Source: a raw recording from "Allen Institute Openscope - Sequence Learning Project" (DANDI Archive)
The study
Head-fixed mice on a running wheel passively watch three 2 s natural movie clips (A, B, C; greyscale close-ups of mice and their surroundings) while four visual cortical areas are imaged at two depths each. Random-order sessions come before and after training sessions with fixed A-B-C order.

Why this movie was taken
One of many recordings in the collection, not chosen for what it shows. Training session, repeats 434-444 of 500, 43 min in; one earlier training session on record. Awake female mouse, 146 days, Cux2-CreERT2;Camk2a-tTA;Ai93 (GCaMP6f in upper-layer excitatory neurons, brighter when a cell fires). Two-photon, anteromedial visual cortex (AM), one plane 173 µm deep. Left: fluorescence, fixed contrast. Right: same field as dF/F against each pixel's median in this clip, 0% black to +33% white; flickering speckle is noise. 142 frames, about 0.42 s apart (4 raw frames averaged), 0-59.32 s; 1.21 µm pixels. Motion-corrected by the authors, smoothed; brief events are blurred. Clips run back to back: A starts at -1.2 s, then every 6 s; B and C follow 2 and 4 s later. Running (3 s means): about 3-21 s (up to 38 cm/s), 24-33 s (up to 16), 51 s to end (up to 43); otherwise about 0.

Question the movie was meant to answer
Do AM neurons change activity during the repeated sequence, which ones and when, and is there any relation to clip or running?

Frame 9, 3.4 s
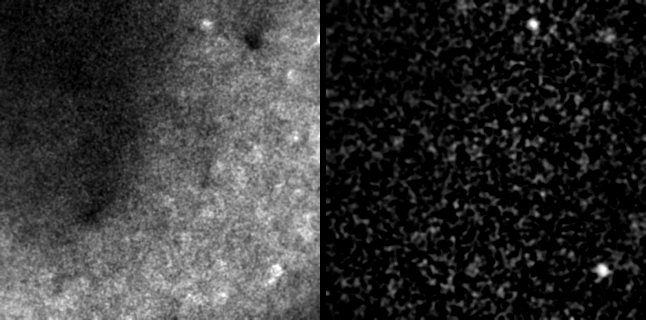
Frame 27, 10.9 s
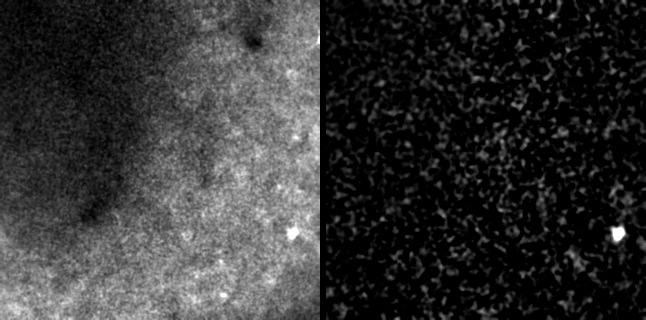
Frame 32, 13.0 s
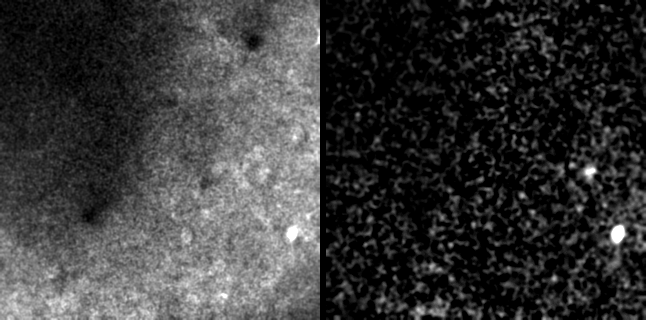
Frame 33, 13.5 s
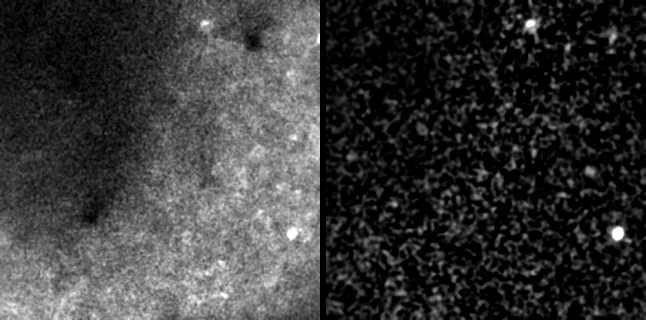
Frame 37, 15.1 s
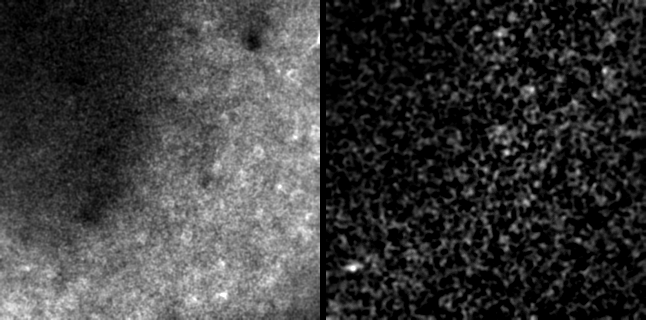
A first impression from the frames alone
Near-vessel neuron answers clip C mainly when the mouse is still, starting or stopping, not during sustained running. Frames and notes: early C bursts occur at 3.4, 21.0, 33.2 and 39.1 s. Set against the running record, the four C repeats within sustained running (onsets near 8.8, 14.8, 26.8 and 56.8 s) give no convincing burst from this soma. The six C repeats in stillness or at a running transition give four. Its display-saturating bursts (33.2-33.7, 39.1, 49.2 s) fall at a running offset or in stillness, while the running-time B response at 13.5 s is weaker. The notes stressed that running is unnecessary, but not that running may suppress or mask the response. Established: locomotion raises some visual cortical neurons and lowers others. Inference: this cell has visual drive that is turned down during running, or turned up at running offset, the reverse of the margin cell in the same plane. The counts are small, the split was made after seeing the data, and running is known only as 3 s means.

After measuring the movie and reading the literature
One visual neuron responds less often during running
One neuron in a higher visual area of an awake mouse gave a clear flash after 2 of 11 starts of clip B or C at running speed but 5 of 9 when slow or still, and the same cell leaned the same way in a recording from the day before; the counts are small, the cell often failed to respond even in a mouse that never ran, and the cause is untested.

What cannot be settled comes first. The claim needs full-rate wheel, pupil and gaze data over all 500 repeats, which are not here. Its running-offset part failed in the second movie (p 0.22), and the count for clip C alone did not clearly repeat there (1/4 running v 2/6 slow).

What is seen is a compact soma whose dendrites light up with it. Clip C drove it above 4 SD in four of ten repeats, at the times the reader named, and in none of four inside sustained running. Strictly still C repeats gave only one of three; transitions gave three of three. The split was made after seeing the data (two-sided p 0.076), and a 59 s excerpt with few running bouts could give it by chance.

The same cell can be found in both other sessions of this mouse. In the previous day's session, B and C onset responses together again fell with speed: 1 of 8 at running speed, 6 of 12 slower; in the main movie 2 of 11 and 5 of 9. Spearman values are -0.51 and -0.54. Circular shifts give p 0.070 and 0.042 with interpolated speed, 0.035 and 0.007 with 3 s bins. Adding time-reversals gives 0.039 and 0.021, jointly about 0.002. The cell ranks 3rd and 2nd most negative of 45 sites, and the relation stays when post-offset trials are removed. Whole-trace correlations are weak.

In the random-order session the mouse never ran, yet C gave 3 of 8 and B 8 of 11 responses. Silence without running is common, and this is not a clip C cell.

Focus change is unlikely in the main movie: run and still images differ no more than two still halves, and a focus proxy is unrelated to the response, although ROI baseline is about 5% lower in running. It is a live rival in the second, where the proxy tracks speed (-0.77) and controlling for it reduces the relation to -0.36.

Inference: this one cell's onset responses are less likely during running or accompanying arousal, about 55%. Suppression as a cause is untested, and nothing is claimed for other cells; population event rate was higher in running.

The nearest known result makes this ordinary: in Allen two-photon data running often goes with lower activity in AM during stimuli, with both signs of cell in every area (PMC8967903). V1 cells keep their modulation across two weeks (PMC5289925). The record reports no such analysis, and no project paper was found. What remains is one further example followed over two days.

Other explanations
1. Chance failures of an unreliable cell, about 28%. For: in rec_16015366, with no running, C gave 3 of 8 and B 8 of 11; at that C rate 0 of 4 has p 0.15. In rec_16015382 the four C trials of the first 24 s, in stillness, were 0.08-0.12. Rank 3 of 45 in the second movie is not rare. Against: same sign in both movies.
2. Axial or brain motion during running, about 15%. Main movie, against: run-still structure SD 0.016 v 0.018 between still halves; focus proxy unrelated to response (rho -0.06), partial speed relation -0.57. ROI baseline is 1246 running v 1307 still, about 5% lower, in the direction of this rival, though the still value contains more activity. Second movie, for: focus proxy v speed -0.77, v response 0.38, partial speed relation falls to -0.36; structure SD 0.019 v 0.012; but ROI baseline differs only 0.5%. Some events light mainly the upper soma rim, but so do decay frames in stillness.
3. Offset or transition response instead of suppression: main movie 2/2, p 0.021; second movie 2/2, p 0.22. Four offsets in all; not established.
4. Pupil, gaze or arousal rather than running: not separable here, included in the main explanation.
5. Processing: a bright compact soma with dendrites cannot come from the display, excerpting or dF/F median, and I measured from the left panel. But averaging 4 raw frames, spatial smoothing and ROI averaging can hide brief or weak responses, and the 59 s excerpt holds only 10 C trials with few running bouts, so excerpting could by itself produce a 4/6 v 0/4 split by chance.

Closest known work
- PMC8967903 (opened, passages), Christensen & Pillow 2022, the nearest: Allen Brain Observatory GCaMP6f, awake mice, natural movies included. Same: in AM (with PM and RL) higher running speed often goes with lower activity, specifically during stimuli, and every area has positively and negatively tuned cells. Differs: population statistics, other stimuli; no cross-day single cell with these clips. What is left as new: one further cell, followed across two running sessions.
- PMC5289925 (opened, passages): V1 excitatory cells keep a characteristic locomotion modulation over 14 days, including negative correlations. Same: modulation stable per cell. Differs: V1, sized stimuli.
- PMC12796763 (opened, passages): locomotion enhances visual speed encoding in AM and PM. Differs: electrophysiology, coding rather than suppression.
- PMC5030095 (abstract only): state modulation by cell type in V1.

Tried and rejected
- Main-movie C split as proof: post hoc, two-sided Fisher p 0.076.
- 'Mainly when still': strictly still C is 1 of 3.
- 'Answers clip C': B drives it in 8 of 11 v C 3 of 8 in the random session.
- C-specific repeat: 1/4 v 2/6 in the second movie.
- Offset boost: not significant in the second movie (p 0.22). At window 2 or 3 s that movie has no post-offset trial, so its printed p of 0.000 there is void.
- Field-wide silence in running: population event rate is higher in running.
- Most negative of 45 sites: true for mean run-minus-still in the main movie only; in rec_16015382 the cell is not among the six most negative on that measure. By onset response it ranks 2 and 3 of 45.
- Joint p of 0.0 in a check: restricted shifts; replaced by checks.
- B-to-C preference change: not significant.

